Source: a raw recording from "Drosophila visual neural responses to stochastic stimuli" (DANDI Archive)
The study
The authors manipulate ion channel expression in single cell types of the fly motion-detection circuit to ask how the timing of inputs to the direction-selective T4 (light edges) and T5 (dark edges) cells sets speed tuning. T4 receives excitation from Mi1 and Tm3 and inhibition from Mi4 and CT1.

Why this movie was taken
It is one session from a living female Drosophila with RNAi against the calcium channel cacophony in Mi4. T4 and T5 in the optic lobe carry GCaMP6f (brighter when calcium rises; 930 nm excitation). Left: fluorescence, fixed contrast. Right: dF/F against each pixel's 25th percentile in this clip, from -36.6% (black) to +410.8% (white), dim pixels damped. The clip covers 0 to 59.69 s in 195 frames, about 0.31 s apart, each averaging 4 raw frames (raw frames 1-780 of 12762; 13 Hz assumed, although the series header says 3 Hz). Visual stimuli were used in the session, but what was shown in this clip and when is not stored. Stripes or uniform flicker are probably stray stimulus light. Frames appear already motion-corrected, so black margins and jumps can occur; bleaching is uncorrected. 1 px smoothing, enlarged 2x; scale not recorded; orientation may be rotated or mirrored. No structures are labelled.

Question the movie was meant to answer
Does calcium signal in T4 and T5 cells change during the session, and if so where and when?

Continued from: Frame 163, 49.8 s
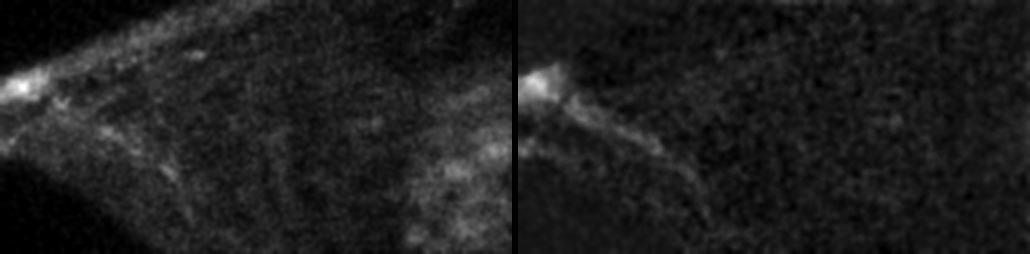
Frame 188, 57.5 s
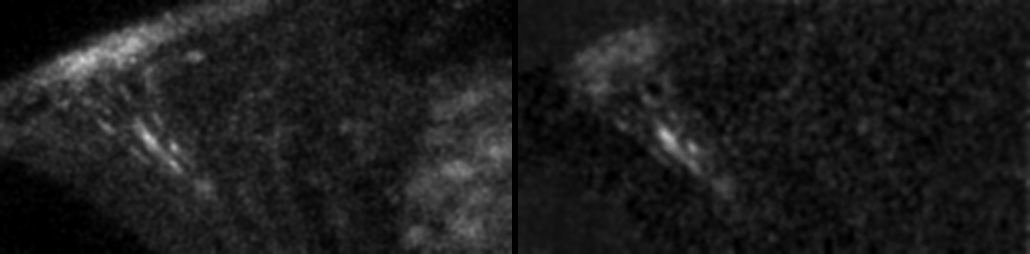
The fifth bout of T4/T5 activity ends, the arbors fall quiet under a dark screen, and a sixth bout begins. The tip patch stays strong until about 51 s, then fades together with the lower-border fibre, with only traces left at 52.3 s and near-baseline calcium at 53.5-55.1 s. Their joint decline fits connected or co-driven neurites, and its length suggests waning drive, not GCaMP6f decay alone. Stray light is at its floor from about 51 s and the probable cell bodies remain well resolved, so this quiet reflects low calcium without visual drive rather than defocus.

A faint lower-border streak appears at 56.3 s. The upper band rises from 56.9 s, a little way out from the tip, and by 57.5 s calcium is raised more strongly in parallel oblique neurites inside the wedge. The sites and their pairing closely resemble the 8.9 s bout. Stray light has barely begun to climb, again as at 8.9 s, so a new brightening edge is probably entering the field and driving T4 dendrites and their neurites.

The isolated spot near the upper border holds its place, arguing against a large shift. Mi4's role remains untested.

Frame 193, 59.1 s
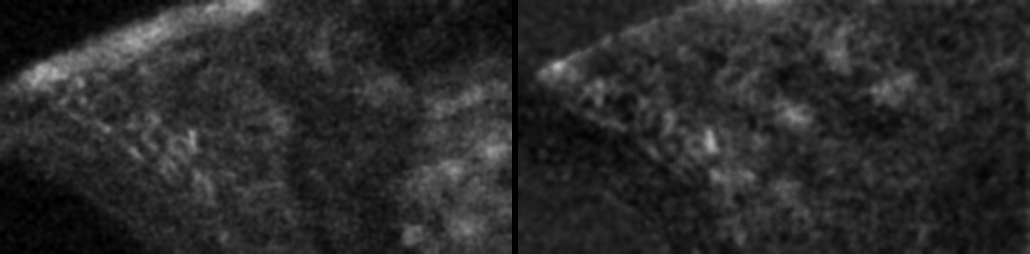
The sixth bout spreads through the T4/T5 arbors as the scene brightens. From 57.8 to 58.5 s, the oblique neurites lose their bright core while signal reaches farther along their course and into a beaded cluster. The raised upper band widens at the same time, then its signal divides, one part moving toward the tip and another outward to the far end by 59.1 s. This repeats the order seen at 8.9-11.1 s, so the same brightening stimulus may be driving the same T4 dendrites and neurites again.

Stray light climbs steeply over these frames and adds an even haze to the whole field. Above that haze, a thin process and patches appear deep in the wedge toward the patchy zone at 58.8 s, and by 59.1 s there are several separate patches, as expected when terminals follow the band.

A sharp dF/F rim now follows the upper border and fibre texture changes, so slight movement may contribute, but the probable cell bodies shift very little. The streak that persists within the cluster is probably still active. The lower border layer stays quiet, again separating brightening from darkening responses. Mi4's role remains untested.

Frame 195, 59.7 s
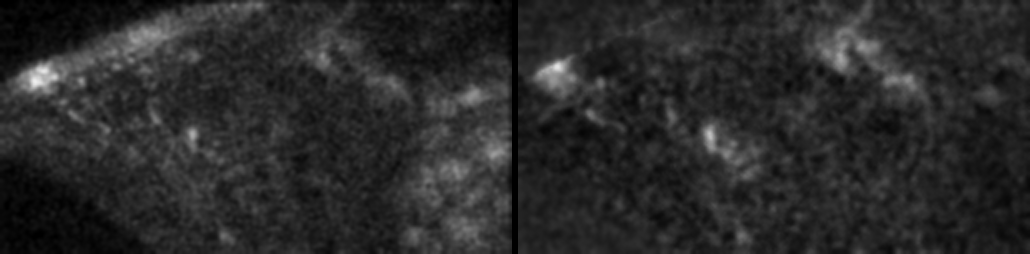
Calcium in the T4/T5 arbors keeps rising at several separate sites, so the sixth bout is still under way when the clip ends. The patch near the tip strengthens at each step to near saturation in raw fluorescence, while the rest of the upper band dims. A short fibre beside it sharpens by 59.7 s. The tip also became the strongest part of the band about 2 s into the response that began at 8.3 s, which again suggests repeated drive to the same T4 dendrites.

Deep in the wedge, toward the patchy zone, the two patches seen at 59.1 s stay nearly in place. The one nearer the upper border brightens steadily; the other dips at 59.4 s, then recovers as a bridge of signal joins them. The mid-wedge patch fades meanwhile. Growth in place points to real calcium rises in terminals or their neurites. The persistent streak peaks at 59.4 s, then signal extends outward from it.

Stray light has stopped climbing over these last frames but remains high, so the scene is brighter than at 57 s. The clip ends before the sequence is complete, and Mi4's role remains untested.

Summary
T4 and T5 cells compute the direction of moving light and dark edges, respectively, and send axons to the lobula plate. T4 compares Mi1 and Tm3 excitation with Mi4 and CT1 inhibition; cacophony RNAi should weaken Mi4 transmitter release. Anatomy suggests that the upper band is medulla layer M10 (T4 dendrites), the lower border layer lobula Lo1 (T5 dendrites), the wedge chiasm and lobula plate, and the patchy zone somata (PMC6797552). Stray light outside the labelled tissue reveals the stimulus: the scene brightens at about 9-13.5, 32.6-38 and from 57.5 s, and darkens at about 21-26 and 46-51 s. The same schedule appears in other flies' recordings, including controls. The arbors respond around each change. Brightening excites the upper band and lobula plate strips; darkening excites the lower border layer and strips, sparing most of the upper band. Calcium travels as continuous fronts: one way through a strip at 11.4-14.5 and 24-26.2 s, the opposite way through a neighbouring strip at 32.3-35.1 and 44.6-47.4 s. Slower local responses occur under steady brightness (16.6-20.6 and about 39-44 s). A clear movement of the brain occurs only at about 2-4 s.

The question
Largely answered for this minute. Calcium changes repeatedly in T4/T5 arbors, and the where and when follow brightening and darkening. The arbors are quiet in the dark at 4-7.7, 28.3-31.7 and 53.5-56 s. The general haze in dF/F at about 10-23, 35-48 and after 58.5 s is additive screen light, not calcium, since it is equally strong in unlabelled regions. The patchy zone's apparent slow rise is mostly this light, although one rounded body truly brightens at 14.5-20 s. Assignment of layers to T4 and T5 rests on position and on light and dark responses. Edge directions and speeds are not stored. Other recordings show comparable timing but different fields of view, so Mi4's role in speed tuning is untested.

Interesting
1. T4 and T5 inputs appear separately: the lower border layer responds only around darkening (24-26.5 and 44.9-49 s), and the main upper band around brightening. This fits known ON and OFF selectivity (PMC5582866). Confidence is moderate to high. The extreme tip breaks the rule, rising late in darkening (26-27 and 48-51.5 s), perhaps because T5 neurites overlap there. Test with T4- and T5-specific drivers.

2. Opposite fronts use neighbouring strips, each shared by one brightening and one darkening sweep. T4 and T5 subtypes tuned alike share a lobula plate layer (PMC6338461), so these may be two direction-specific layers. The fronts also run oppositely relative to the tip in the upper band (12.3-13.5 s) and lower border layer (24.6-26.2 s), as inversion between medulla and lobula in the second chiasm (PMC6797552) might produce. Confidence is moderate, with one pair per direction. Test with logged edge directions and layer markers.

3. An oblique fibre follows the upper-band patch near, but not at, the tip. Thin processes also link the band (13.5 s) and the lower border layer (25.2-25.5, 46.2-46.8 s) toward active strips. They may be T4 and T5 axons; confidence is moderate for co-activity, low for connection. Test with sparse labelling and volumetric imaging.

